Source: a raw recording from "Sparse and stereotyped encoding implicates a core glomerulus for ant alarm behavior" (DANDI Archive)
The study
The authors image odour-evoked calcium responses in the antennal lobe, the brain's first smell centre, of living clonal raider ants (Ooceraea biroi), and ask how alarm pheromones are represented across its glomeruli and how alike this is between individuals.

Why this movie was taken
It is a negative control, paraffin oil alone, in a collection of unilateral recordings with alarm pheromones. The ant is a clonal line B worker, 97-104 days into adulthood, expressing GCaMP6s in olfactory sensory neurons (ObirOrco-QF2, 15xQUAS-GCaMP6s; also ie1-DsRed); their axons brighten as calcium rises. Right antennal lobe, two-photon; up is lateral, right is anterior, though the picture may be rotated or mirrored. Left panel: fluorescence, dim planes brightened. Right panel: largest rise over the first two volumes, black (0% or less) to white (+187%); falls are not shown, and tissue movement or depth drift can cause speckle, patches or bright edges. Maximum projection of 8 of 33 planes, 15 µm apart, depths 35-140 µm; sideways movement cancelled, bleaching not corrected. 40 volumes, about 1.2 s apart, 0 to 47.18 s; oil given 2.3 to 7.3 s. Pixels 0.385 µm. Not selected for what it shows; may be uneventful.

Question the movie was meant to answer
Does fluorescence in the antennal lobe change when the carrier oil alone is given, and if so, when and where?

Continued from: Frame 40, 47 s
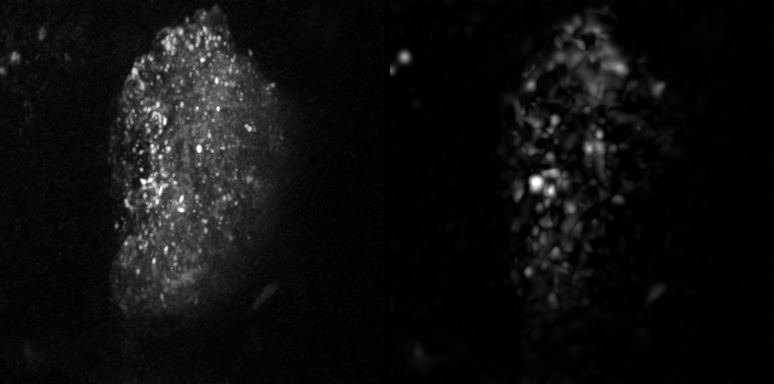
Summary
Orco-expressing sensory axons carry antennal input to the lobe's glomeruli, where calcium entering their terminals brightens GCaMP6s. Known odour responses appear as coherent glomerulus-sized rises. Here the two volumes before the oil already differ about as much as the first volume after it, so the brain was probably moving before delivery began. A patchy medial rise shows at 2 s, largely fades by 4 s and returns as a mesh by 8 s. Three mid-lobe patches arise at 5 to 6 s, two of them where granules appear. Afterwards the lobe keeps shifting: a crescent lights the medial border at 15 s, the posterior interior comes and goes from 10 s, and the whole pattern drops within one volume at 35 and 40 s. One medial granule switches on at 2, 10, 16 to 17, 21 to 22 and 29 s, always with the mesh. Beneath this runs a one-way drift: a beaded process beyond the posterior edge fades between 17 and 23 s and never returns. The change map grows as the lobe's picture departs from baseline, while total displayed fluorescence stays within about 5%. Tissue crossing the sampled planes explains most of this better than sensory firing.

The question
The movie answers this partly. Fluorescence does change locally, from the first volume after the baseline onward, mainly at the medial end and later in the posterior interior and mid-lobe. However, no glomerulus clearly rises with the oil and decays after it. The first medial rise comes about 2 s before a pheromone begins to drive glomeruli in this ant, fades while oil still flows, and recurs long after. The largest changes come at 30 and 39 s. In this ant's recording with 3% 4-methyl-3-heptanone, one compact glomerulus climbs smoothly from 6 s, more than doubles by 10 s and is back near baseline by about 30 s; at roughly the same place the oil gives at most about 30%, no more than surrounding speckle. A smooth mid-lobe patch at 5 to 7 s is the best candidate for a weak response to oil or airflow. One trial with this much movement cannot settle it, or tell whether delivery triggered any shift.

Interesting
1. The brain revisits similar positions (21, 27 and 29 s look nearly alike) while also drifting. Gut, muscle or haemolymph pumping might push it; in this laboratory's similar preparation the ant is glued down and its antennae restrained (PMC11265976), which makes an internal source plausible. I am fairly confident of the recurrence and drift, but not of the cause. Fast imaging of one plane, with simultaneous video of the mouthparts, could test this.

2. Compact bright granules crowd the posterior and lateral lobe. They could be axon swellings, reporter aggregates or autofluorescent material accumulating with age. Their presence is clear, their identity unknown. Imaging ants without GCaMP6s, comparing young and old workers, and co-staining axons would separate these.

3. Two smooth rises match no obvious granule: the mid-lobe patch nearest the medial end at 5 to 7 s, and a diffuse rise near the lateral end, on and off from 6 s. They might be sensory input, or a different layer of neuropil brought into view. My confidence in activity is low, because the lateral rise waxes and wanes with the whole lobe and drops by about a third at 35 s. Denser depth sampling, registered in three dimensions to a calcium-independent label in the same tissue, could test it; if either survives, silencing or cutting the antennal nerve should abolish sensory firing.

